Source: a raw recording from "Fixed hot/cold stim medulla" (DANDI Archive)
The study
The authors image calcium by two-photon microscopy in live larval zebrafish while the water flowing past is warmed and cooled, and ask how neurons of the medulla represent hot and cold stimuli.

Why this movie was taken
It is one of many recordings, not chosen for what it shows. Optical planes were recorded one after another, each during its own run of the same temperature sequence. This is plane index 9 of fish 76 (5 days post fertilisation, nac -/-; Elavl3-H2B:GCaMP6s), aimed at the medulla (hindbrain); neighbouring regions may be included. The indicator is in neuronal nuclei: each small spot is a nucleus, brighter when its neuron is active. One grey panel, 0-1068 s, 171 frames, each a 6.3 s average of 15 raw frames, so faster changes are blurred. Pixels 0.893 µm; no scale bar or clock. Approximate temperatures: 24.8 °C at 0 s; 19.1 by 78 s; 24.7 by 103 s; 30.1 by 161 s; 28.5 by 194 s; about 33 at 215-225 s; 31.7 by 318 s; 18.7 by 417 s, held to 497 s; about 25 at 543-626 s; 31.9 at 661-732 s; 25.7 by 809 s; 18.7 by 924 s, held to 971 s; 28.0 by 1008 s; 25.2 by 1051 s; 29.3 at the end. Lightly smoothed, fixed contrast; motion and bleaching uncorrected. Speckle is photon noise; focus can drift; orientation may be rotated or mirrored.

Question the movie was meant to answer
Does nuclear fluorescence in this plane change with water temperature, and if so, where and when?

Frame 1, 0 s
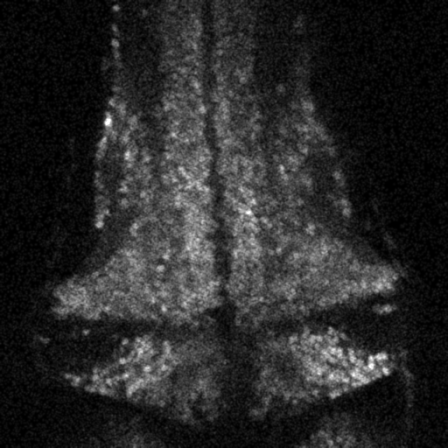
The neurons here belong to the hindbrain of a 5-day-old zebrafish, whose medulla turns sensory input into commands for swimming and turning. Two halves flank a dark midline with few labelled nuclei. The medulla narrows toward what is probably the spinal cord and widens rostrally. Beyond a nucleus-poor band, perhaps ventricle or neuropil, two dense clusters are probably cerebellar, with the tectum's edge possibly beyond them.

In other larval zebrafish work, trigeminal and other somatosensory neurons carry skin temperature into the hindbrain, where some neurons follow heating, some cooling, and some the rate of change. Firing opens voltage-gated calcium channels. Calcium reaching the nucleus brightens H2B:GCaMP6s, which decays over seconds, so this movie can report sustained or slow responses but not single spikes. The cooling and warming cycles test whether such neurons lie in this plane, and repetition helps separate responses from drift or spontaneous activity.

At about 24.8 °C, before the first cooling, most medullary nuclei show modest, fairly even fluorescence. Scattered nuclei beside the midline and along the lateral margin are brighter, as are the presumed cerebellar clusters. One frame cannot separate activity from indicator expression or nuclear packing, so this is the starting reference, not yet evidence of temperature coding.

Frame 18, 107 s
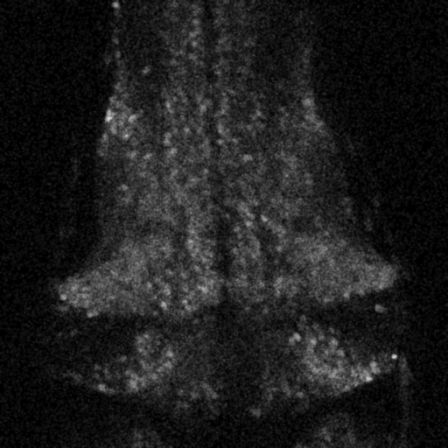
During the first cooling, nuclear calcium rises across the hindbrain and then collapses on rewarming, a candidate cold response. After an initial settling decline of about 15% by 31 s, H2B:GCaMP6s climbs from about 50 s and peaks at 75–82 s, near the 19 °C minimum. Rostral wings, caudal columns, lateral margins and presumed cerebellum each gain roughly a quarter, the medial rostral medulla less. Cold-driven or cooling-sensitive input could raise calcium this way. Cooler GFP is also brighter, but probably by too little to explain all of it.

By 107 s, with the water back near 24.7 °C, the signal has fallen by nearly half, well below its value at the same temperature at 0 s. The lateral marginal strings nearly disappear and the medial cerebellar nuclei fade more than the outer ones, leaving ring-like clusters. The surviving nuclei keep their positions to about a micrometre, so most of this change is cells dimming in place, with only a small part left for movement. Fluorescence therefore follows recent thermal history rather than absolute temperature: withdrawal of cold input, or inhibition recruited by warming, could silence these cells. One cooling cannot separate a cold response from spontaneous change; the next one offers a test.

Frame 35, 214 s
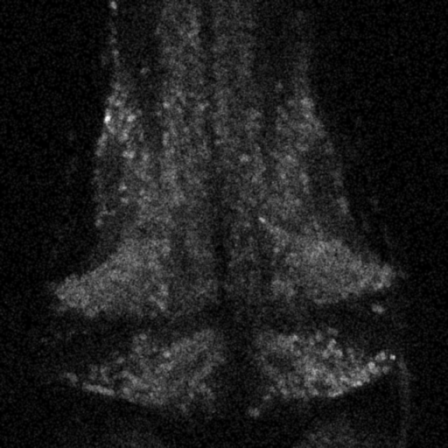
Warming toward 30 °C leaves the medulla at its quietest so far, then heat begins to bring some cells back, most clearly in the medial cerebellum. H2B:GCaMP6s falls in medulla and presumed cerebellum until about 160 s. GFP is dimmer when warm, but not by this much, so lower firing probably contributes. From about 160 s, just after the water passes 30 °C, medial and outer-edge nuclei of the presumed cerebellum roughly double in brightness by 207 s, filling the rings into wedges, while the medulla recovers more modestly. The rise does not reverse as the water eases to 28.5 °C, so it does not simply track temperature.

The nuclei visible before and after occupy the same positions to within about 2 µm, so activation of previously dim cells explains the wedges better than a new layer entering the plane. Heat-driven mossy-fibre input to granule cells is one possible source. The medial rostral medulla stays nearly dark. Lateral marginal strings begin to reappear by 214 s, now in hot water, so they are not purely cold-driven.

One bright nucleus in the caudolateral margin fades to about a third by 125 s, after rewarming, and is bright again by about 200 s while its neighbours stay in place: probably a transient suppression of that cell.

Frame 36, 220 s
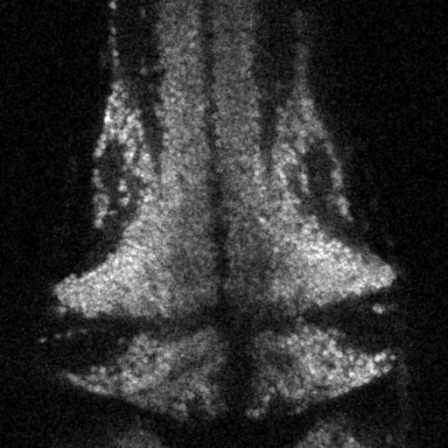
The hindbrain abruptly enters a widespread state of high nuclear calcium near the 33 °C peak, the strongest candidate so far for a heat-evoked response. Within about 6 s, H2B:GCaMP6s roughly doubles in the presumed cerebellum, the medial columns and the medial rostral medulla, and roughly triples in the rostral wings, the lateral margins and the tectum's probable edge. The medial rostral medulla remains much dimmer than the wings.

The nuclei that were faintly visible at 214 s light up in the same positions, so this is activation in place rather than a new layer. Heat's direct effect on GFP would cause dimming, and the regional differences argue against a change in illumination. The lateral pockets look sharper mainly because the nuclei around them brighten.

Strong heat input may have recruited arousal and escape circuits. The near-uniform recruitment of nuclei across regions, however, looks more like hyperexcitation, such as a heat-induced seizure, or a spreading depolarization, a slow wave of near-complete depolarization that high temperature can trigger in rodent brain tissue (PMC10445687). One abrupt event cannot separate these, or exclude a spontaneous one.

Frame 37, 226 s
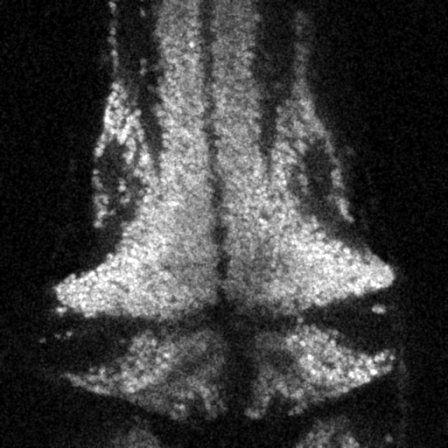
The high-calcium state is still building, and the midline parts of the medulla are now catching up. H2B:GCaMP6s roughly doubles again in the medial rostral medulla on both sides of the midline and gains about 70% along the medial columns toward the cord. The wings, which had risen first, gain about a third, and the presumed cerebellum, tectal edge and lateral strings only some 10–20%.

Recruitment therefore ran from lateral and rostral territories toward the midline within one or two frames. The order may reflect a propagating wave of depolarization or seizure-like firing, sequential recruitment of premotor circuits, or slower nuclear calcium entry medially; at 6 s per frame these cannot be separated. The water is just past its 33 °C peak.

Nuclei keep exactly the same positions as in the previous frame. The dark midline narrows because the cells beside it light up, so movement is not needed to explain it. The medial rostral medulla, nearly dark before the burst, is now full of labelled nuclei: these cells were present but at low calcium.

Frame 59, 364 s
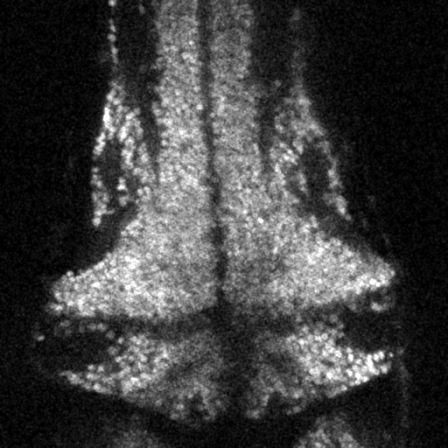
The hindbrain's high-calcium state persists for more than two minutes, easing only slightly while the water is still hot. H2B:GCaMP6s falls by about 15–20% in the rostral wings by 251 s and less elsewhere, then stays nearly level through 320 s with the water near 32 °C, still several times its pre-burst level. Indicator decay takes seconds, so calcium is being held high, by continuing discharge, sustained depolarization or impaired clearance. Nuclei across each half are unusually uniform, as if nearly all cells were loaded together rather than a tuned subset. The small early decline may be calcium clearance or adaptation after the first surge.

As cooling brings the water to roughly 26 °C by 364 s, nuclear signal rises again by about 15%, most in the presumed cerebellum and tectal edge, and an arc of nuclei in the nucleus-poor band beside the cerebellum roughly doubles in brightness. Cooler GFP contributes to this, but the regional differences suggest that some cells are also gaining calcium. Nuclear positions hold, so the arc probably brightens in place.

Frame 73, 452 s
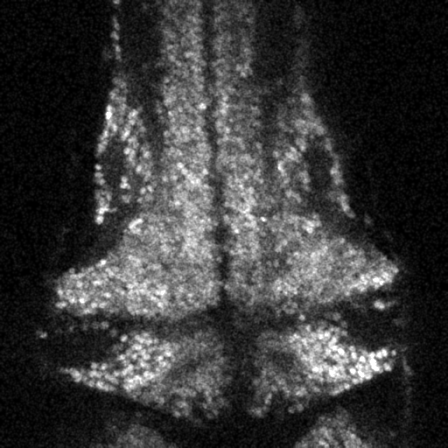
Cooling toward 18.7 °C divides the hindbrain: the presumed cerebellum and tectal edge gain nuclear calcium while the medulla first holds its bright state and then starts to lose it. H2B:GCaMP6s in the cerebellum rises another 15–20% and in the tectal edge about 40%, both peaking around 415–435 s, soon after the water reaches its coldest. The medial rostral medulla also edges up until about 414 s. Cooler GFP adds to this, but the rise differs strongly between regions, so cold-driven firing in these areas is likely to contribute.

The rostral wings, lateral columns and caudal columns instead fall by roughly a quarter, mostly after 410 s, leaving individual nuclei standing out. As cooling should brighten GFP, their nuclear calcium must be falling, probably as the long heat-triggered state finally clears. The nuclear map matches the earlier bright state apart from a drift of about 2 µm, so changing depth is not the main cause.

A small cluster at one rostrolateral medullary edge brightens by about 396 s and persists through 452 s, as do some medial nuclei on both sides of the midline. These are candidate cooling- or cold-responsive neurons. The caudolateral marginal group declines with the lateral medulla.

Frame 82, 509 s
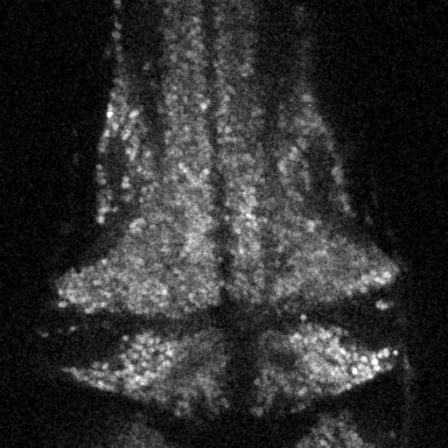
Hindbrain calcium keeps running down during the cold hold, with no new burst as rewarming starts. H2B:GCaMP6s fades by roughly a quarter across the rostral wings, columns and tectal edge and by a fifth in the presumed cerebellum, mostly before the water begins to warm after 497 s, so rewarming did not start it. This probably combines slow clearance of the heat-triggered state in the medulla with adaptation of the cold-linked rise in the cerebellum. Nuclear positions hold, and the unequal losses argue against uniform bleaching as the main cause.

Narrow bands beside the midline in the rostral medulla dim only about half as much as their lateral neighbours and so stand out on both sides. Other work shows that larval hindbrain neurons are arranged in longitudinal stripes; these may be cells with higher resting activity, a slower decline, or simply more indicator. They do not brighten, so this is not evidence for cold activation. The rostrolateral edge cluster loses less than its surroundings and remains a candidate, though its slow decline prevents judging an off response yet.

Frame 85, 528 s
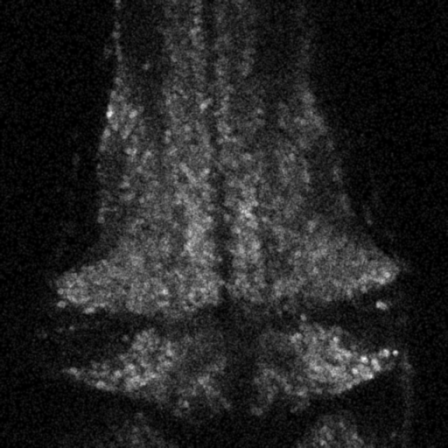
Rewarming silences rather than activates: within about 20 s nuclear calcium drops across the whole plane. From 509 to 528 s H2B:GCaMP6s falls by about a third in the rostral wings and caudal columns, 40% in the presumed cerebellum and tectal edge, and 60% in one lateral marginal string, with the medial rostral medulla losing least, about a quarter. Warming of 2–3 °C dims GFP only slightly. Withdrawal of cold drive, or inhibition recruited by warming, fits a fall this fast and widespread better, and the first rewarming did the same.

The dark pockets beside the marginal strings do not fill with nuclei. Their own weak signal also falls, but less than that of the strings, so the contrast that outlined them disappears. Individual nuclei remain in register with the earlier frames, and cerebellar clusters soften because their brightest cells dim most. Only a small depth change need be invoked.

The rostrolateral edge cluster dims with its neighbours, so this is not a selective cold-off response. The paramedian bands still stand out because they lose less.

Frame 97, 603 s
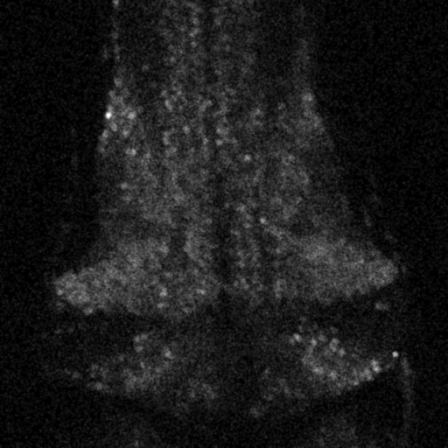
The medulla settles into a low-calcium state as the water steadies near 25 °C, with no activation tied to temperature. H2B:GCaMP6s falls quickly until about 553 s and then only slowly in the wings, lateral columns and margins, whereas the medial rostral medulla keeps declining and halves overall. The medial cells of the presumed cerebellum fade more than its outer cells, so filled wedges become rings around a dim core, as after the first rewarming. Nuclei retain their positions, so these cells are probably quiet rather than out of the plane. An oblique row of nuclei between the medial column and one rostral wing is unmasked as its surroundings dim.

One nucleus in the caudolateral margin behaves differently. It dims to under half by about 553 s and is bright again by about 590 s, in place and beside neighbours that stay steady, as it did after the first rewarming. A transient inhibition by warming is a plausible reading, though only one cell shows it clearly.

The paramedian bands now fade to the level of their neighbours, so they were not simply richer in indicator; their calcium fell later than that of the surrounding cells.

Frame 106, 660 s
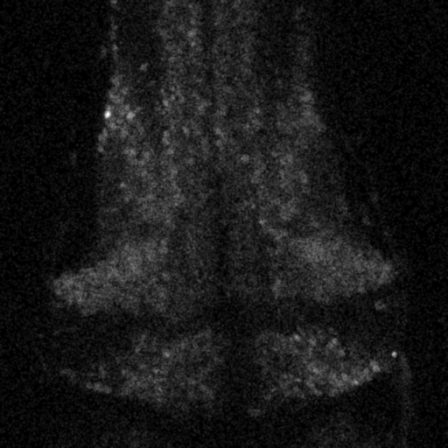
Heating toward 32 °C quiets the medial medulla while recruiting cells in the presumed cerebellum, without yet triggering a burst like the one near the 33 °C peak. The medial rostral medulla loses about half its H2B:GCaMP6s signal between 603 and 653 s, mostly once warming begins, and its distinct nuclei fade on both sides of the midline. From about 647 s, near 29 °C, medial and outer-edge cerebellar nuclei brighten by some 40%, filling the rings into wedges by 660 s.

The first heating gave the same pairing at about the same temperature, so the change is reproducible and linked to heat. Nuclei visible in both states keep their positions to about a micrometre, so heat activation of previously dim cerebellar neurons, with medial medullary silencing, now explains the pattern better than a shift in depth. Granule cells receiving heat-related mossy-fibre input are possible candidates. Heat's dimming of GFP may add to the medullary loss but cannot fill the wedges.

By 660 s the caudal columns and caudolateral margins also begin to rise by 10–20%. The coming hot hold tests whether the burst recurs.

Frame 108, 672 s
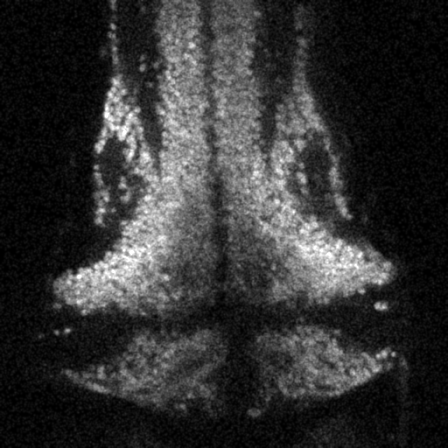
The medulla re-enters a widespread high-calcium state seconds after the water reaches about 32 °C, making a heat-triggered event more likely than a coincidental burst. H2B:GCaMP6s first jumps two- to threefold in the caudal columns and caudolateral groups at 666 s, then triples in the rostral wings by 672 s, when the presumed cerebellum has doubled and the medial rostral medulla has begun to rise. The probable tectal edge is still dim.

This is a wave moving rostrally from the cord end along both halves at very roughly 25–40 µm/s, given 6 s frames. That is close to spreading depolarization in mouse cortex, about 2 mm/min (PMC10445687), and slow for ordinary synaptic recruitment. A heat-induced seizure wave could look similar. The first burst began instead in cerebellum, tectal edge and lateral margins, so the starting site seems to vary, while the medial rostral medulla lags both times.

Nuclei light up where they were faintly visible before. The lateral pockets also brighten, and stand out only because the strings around them brighten far more, so returning focus is not needed to explain the event. A struggle could accompany it, but no behaviour is recorded.

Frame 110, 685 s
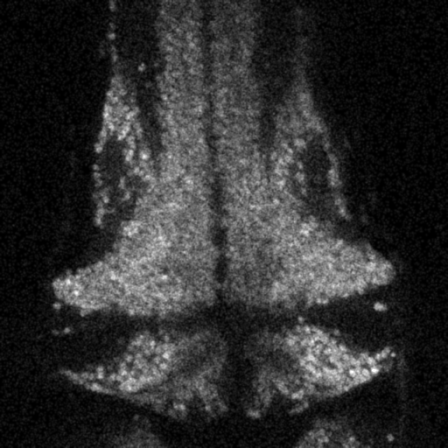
The wave passes on: high calcium reaches the medial rostral medulla, the presumed cerebellum and then the tectal edge while the regions it reached first decline. By 678 s the medial rostral medulla has filled in on both sides of the midline and cerebellar nuclei have gained another 50%, while the caudal columns have already lost a fifth. By 685 s the tectum's probable edge has more than doubled, whereas the caudal columns fall by another third and the rostral wings drop by more than a third.

The water stays near 32 °C throughout, so this sequence does not follow temperature. Its caudal-to-rostral order, with decline behind the front, fits a propagating depolarization or seizure front better than tonic coding. The drop in the wings within about 6 s is quick for H2B:GCaMP6s but compatible with decay over seconds, and nuclei remain in place.

The cerebellum's later brightening probably marks the front's arrival, though delayed granule-cell recruitment through mossy fibres would look similar. Unlike in the first burst, where cerebellum and tectal edge rose with the lateral medulla, they come last here.

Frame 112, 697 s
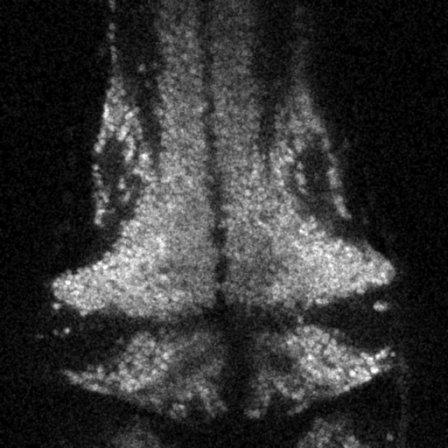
The rostral medulla brightens again while the water holds near 32 °C, so sustained heat may drive repeated surges. H2B:GCaMP6s stays nearly level through 691 s, then by 697 s rises by a third or more across both rostral wings and about 30% in their adjoining lateral columns. The medial rostral medulla and the caudal columns gain less, about 15–20%. Steady temperature makes a new direct heat effect on GFP unlikely; recurrent excitation, a second wave or repeated motor drive could produce such a rebound, though no behaviour is recorded.

Nuclei, lateral strings, dark pockets and cerebellar lobes all keep their positions, so the rebound is a change in calcium rather than in focus. It begins rostrally, unlike the wave at 666 s, which began at the cord end.

The earlier decline therefore did not mark the end of a single transient. The presumed cerebellum changes by only about 5% and the tectal edge hardly at all, so they keep their high calcium without sharing the rebound.

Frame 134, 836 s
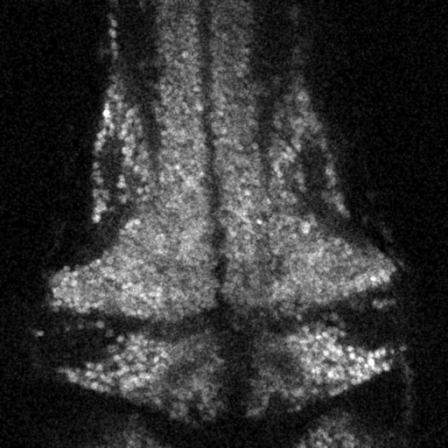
The medulla outlasts its heat stimulus, then starts to leave the bright state as the water settles near 25 °C. By 715 s the caudal columns have recovered to join the rostral wings, and most of the medulla stays bright, even rising slightly, through about 800 s, more than a minute into cooling. H2B:GCaMP6s decays in seconds, so persistent discharge or poor calcium clearance must hold the signal up; cooler GFP adds a little. Between 810 and 836 s, at about 25–26 °C, wings and columns lose about a quarter while nuclei stay in register, so nuclear calcium is falling.

The presumed cerebellum rises by 15–30% until about 810 s, more on one side, and then slips by only 5–8%. The first long cooling gave a similar rise, which strengthens a link to cooling. The arc of nuclei in the nucleus-poor band brightens with it, as then.

One nucleus near the midline stays bright in place while its neighbours dim, and others stand out at a rostrolateral medullary edge, probably the earlier candidate cluster. They may be cooling-responsive; the coming cold hold tests this.

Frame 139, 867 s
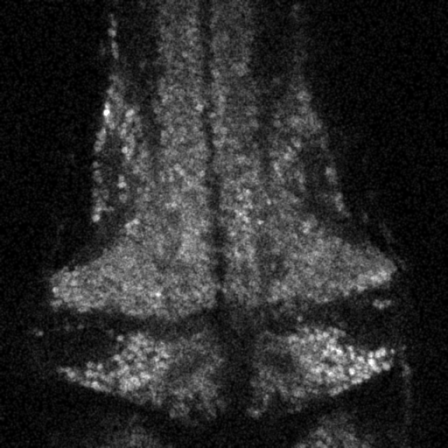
Hindbrain calcium keeps running down although the water barely changes, drifting from about 25.1 to 24.4 °C. H2B:GCaMP6s fades with no abrupt step by about 30% in the wings and columns and 20–25% in the medial rostral medulla. The presumed cerebellar nuclei remain the brightest, but they too lose about 15%, and the arc in the nucleus-poor band loses a third to a half. At nearly steady temperature this is best read as slow relaxation of the heat-triggered state, not a response to cooling, and it resembles the run-down during the first long cold hold, which occurred at a very different temperature. Nuclei keep their positions, so little need be assigned to depth.

Dimming is weak in the paramedian bands, about half that of their lateral neighbours, so they emerge beside the midline as they did in that earlier run-down. Their return at a different temperature suggests neurons that lose calcium more slowly.

The nucleus near the midline and the rostrolateral edge cells now dim somewhat too, weakening both as cooling-responsive candidates. One nucleus in a rostral wing stands out more by 867 s; it is a new but single-cell candidate.

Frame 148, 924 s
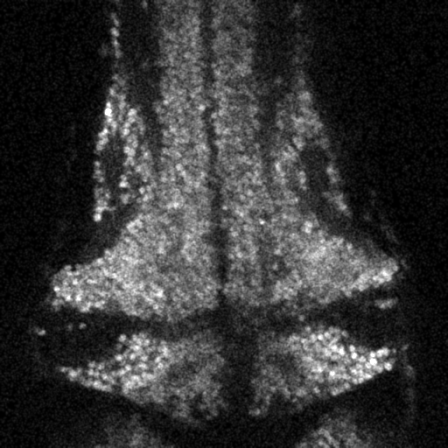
The hindbrain reverses its decline as the water cools again, a widespread rise that fits cold-driven activity. H2B:GCaMP6s bottoms at about 880–886 s and climbs from about 892 s, near 22 °C, through 924 s at 18.7 °C. The rostral wings gain about half, the lateral marginal and caudolateral groups 40–50%, the presumed cerebellum about 30%, the tectal edge about 40%, and the medial rostral medulla only about a fifth. A cooling of a few degrees should brighten GFP only slightly, so cold-driven sensory input probably raises nuclear calcium.

The first cooling brought the same broad rise. In the second, the cerebellum and tectal edge rose too, while the medulla was already bright from the heat burst and declining from it, which probably hid its response. Nuclei keep the same pattern throughout; the lateral pockets look clearer because the nuclei around them brighten, not because focus returns.

The paramedian bands merge as their neighbours brighten more than they do. The single wing nucleus I flagged at 867 s no longer stands out, so it fails as a candidate.

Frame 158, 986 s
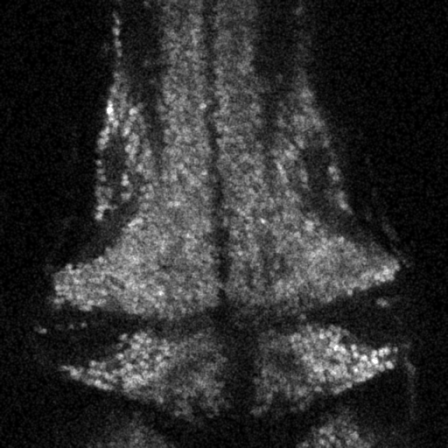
The hindbrain holds its raised calcium through the cold and loses it as soon as rewarming begins, as expected if cold maintains firing. H2B:GCaMP6s edges up until about 942–948 s in wings, columns, presumed cerebellum and tectal edge, then stays nearly level to about 967 s while the water is near 18.4 °C. By 986 s, at about 21–22 °C, wings and lateral columns have lost about a quarter and the presumed cerebellum, caudolateral groups and medial rostral medulla about a fifth since 973 s. Withdrawal of cold input, or inhibition recruited by warming, could let nuclear calcium clear this fast; warming's direct effect on GFP should be smaller.

Nuclei and the lateral pockets stay put, so a shift in depth is not needed. All regions dim at once, so the loss is not confined to a few cold-tuned cells.

During the earlier long cold hold the signal faded instead, but it was then riding down from the heat burst, and the cerebellum and tectal edge had risen on cooling first. Rise in the cold and prompt loss on rewarming have now occurred at the first and third coolings, with a partial version at the second.

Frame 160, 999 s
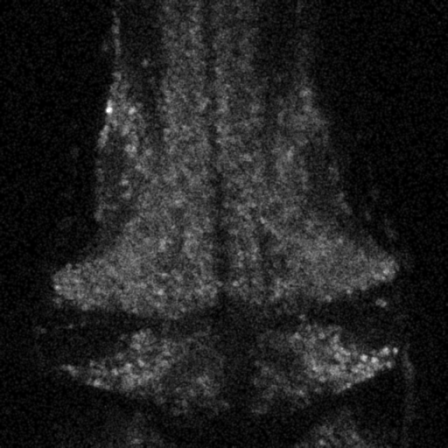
Rewarming keeps silencing the hindbrain: by 999 s, at about 25 °C, nuclear calcium has dropped by a further 40–55% in medulla, presumed cerebellum and tectal edge alike. This is far more than a few degrees of warming should take from GFP. Two earlier rewarmings brought the same collapse, so a reproducible loss of cold-driven activity, or warming-evoked inhibition, is the simplest reading, though it is global rather than selective.

The lateral marginal strings thin and the dark pockets beside them lose their sharp borders because the strings fall most, while the pockets' own faint signal also falls. The medial cerebellum fades slightly more than its outer nuclei, as before. Nuclear positions match those in the cold to about a micrometre, so only a small depth change could contribute.

One caudolateral marginal nucleus is still bright in place as its neighbours fade, though it too has begun to dim. After the two earlier rewarmings it faded later than its surroundings and then recovered, so it is one to follow. Small nuclei also stand out beside the midline in the rostral medulla, probably unmasked by dimming neighbours; none clearly brightens with warming.

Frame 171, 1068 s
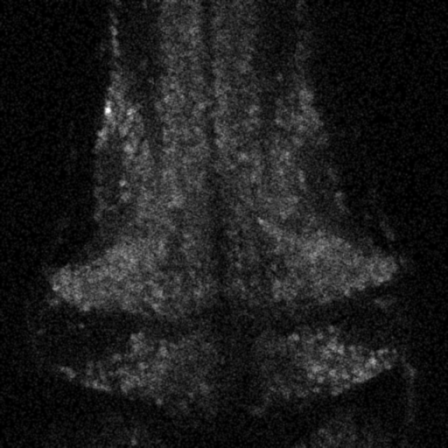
The medulla follows this small warm-cool-warm swing inversely, as it has done outside the heat bursts. H2B:GCaMP6s is lowest at about 1011 s, near 28 °C, recovers by some 40% in the rostral wings, caudal columns and caudolateral groups and 25–30% in the presumed cerebellum by 1049 s as the water cools to about 25 °C, then falls by a quarter to a third by 1068 s near 29 °C, most in the medial rostral medulla and caudal parts. Warmer GFP dims, but too little for this, so warming probably quiets these neurons. No high-calcium burst occurs, consistent with one needing stronger heat.

The caudolateral nucleus fades to under half by about 1030 s and is bright again by 1055 s, while nearby nuclei stay visible in place. It did the same after both earlier rewarmings, so a delayed, transient suppression after rewarming fits better than a layer leaving the plane, although this is one cell.

Across the recording, two sudden surges near 32–33 °C stand out as heat-triggered, and lower fluorescence after each rewarming as the most repeatable temperature effect. Cold brought a rise three times, incomplete in the medulla during the second cooling because the heat burst was still clearing.

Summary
The medulla takes in skin temperature through trigeminal and other somatosensory pathways, known from other work, and turns it into commands for movement. Here H2B:GCaMP6s reports slow nuclear calcium in its neurons. Signal rose during the first cooling (50–82 s), fell by nearly half on rewarming (107 s) and reached a minimum near 30 °C (about 160 s), after which medial cerebellar nuclei brightened. Near 33 °C almost all nuclei lit up within 6–12 s (220–226 s), the medial rostral medulla last. This state eased only slightly in the heat, persisted into cooling, and ran down through the cold hold, while the cerebellum and tectal edge rose until about 430 s. Rewarming left the plane dim (553–660 s). At about 32 °C a second surge swept from the cord end to the tectum (666–685 s), dipped, rebounded at 697 s, lasted to about 800 s and ran down near 25 °C. The third cooling raised signal again (892–967 s) and rewarming removed it by 999 s. The same nuclei stay in register through these changes; pockets look sharp or blurred mainly because the nuclei around them brighten or dim.

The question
Yes. Nuclear fluorescence changes with temperature across medulla, presumed cerebellum and tectal edge, in three ways. First, strong heat (32–33 °C) triggers abrupt, near-global surges at 220–226 and 666–685 s; in another plane of this fish they occurred at 232–245 and 709–722 s, so heat sets them off with variable delay. Four other fish recorded similarly did not show them, so they may be a pathological state of this larva, such as a heat-induced seizure or spreading depolarization, rather than temperature coding. Second, cooling raises and rewarming lowers signal in every cycle, partly masked in the medulla at the second cooling; other fish also brighten in the cold, strongly in some and weakly in one. Third, before each surge, medial and outer-edge cerebellar nuclei brighten from about 29–30 °C. It is not a simple thermometer: at about 25 °C the plane can be bright or dim. Temperature's direct effect on GFP and small depth changes probably contribute but are too small to explain the main events. One caudolateral nucleus dipped after all three rewarmings; no other cell proved reliably tuned.

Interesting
1. The heat surge behaves like a travelling wave. In the second it moved about 270 µm along the medulla in roughly 10 s, or 25–40 µm/s (1.5–2.4 mm/min), close to spreading depolarization in mice at about 2 mm/min (PMC10445687), and its starting site differed from the first. Confidence that it propagates is moderate to high; that it is spreading depolarization, low to moderate. Field-potential recording with fast cytosolic imaging would separate it from a seizure.

2. The hindbrain's state depends on thermal history. Near 25 °C it was dim after cold (603 s) but bright after heat (810 s), because the surge's calcium took minutes to clear. Sustained discharge or impaired calcium clearance could explain this; confidence in the history effect is high, in the cause low. Holding temperature constant after a surge, with and without blockers of firing, would test it.

3. Rewarming quiets the hindbrain below its level at the same temperature earlier, and one nucleus dips tens of seconds later and recovers within about a minute. Withdrawal of cold drive or warming-evoked inhibition are both possible; confidence is moderate for the global effect, low for the cell. A calcium-insensitive red nuclear marker would remove remaining optical effects, and blocking inhibition would separate the two.

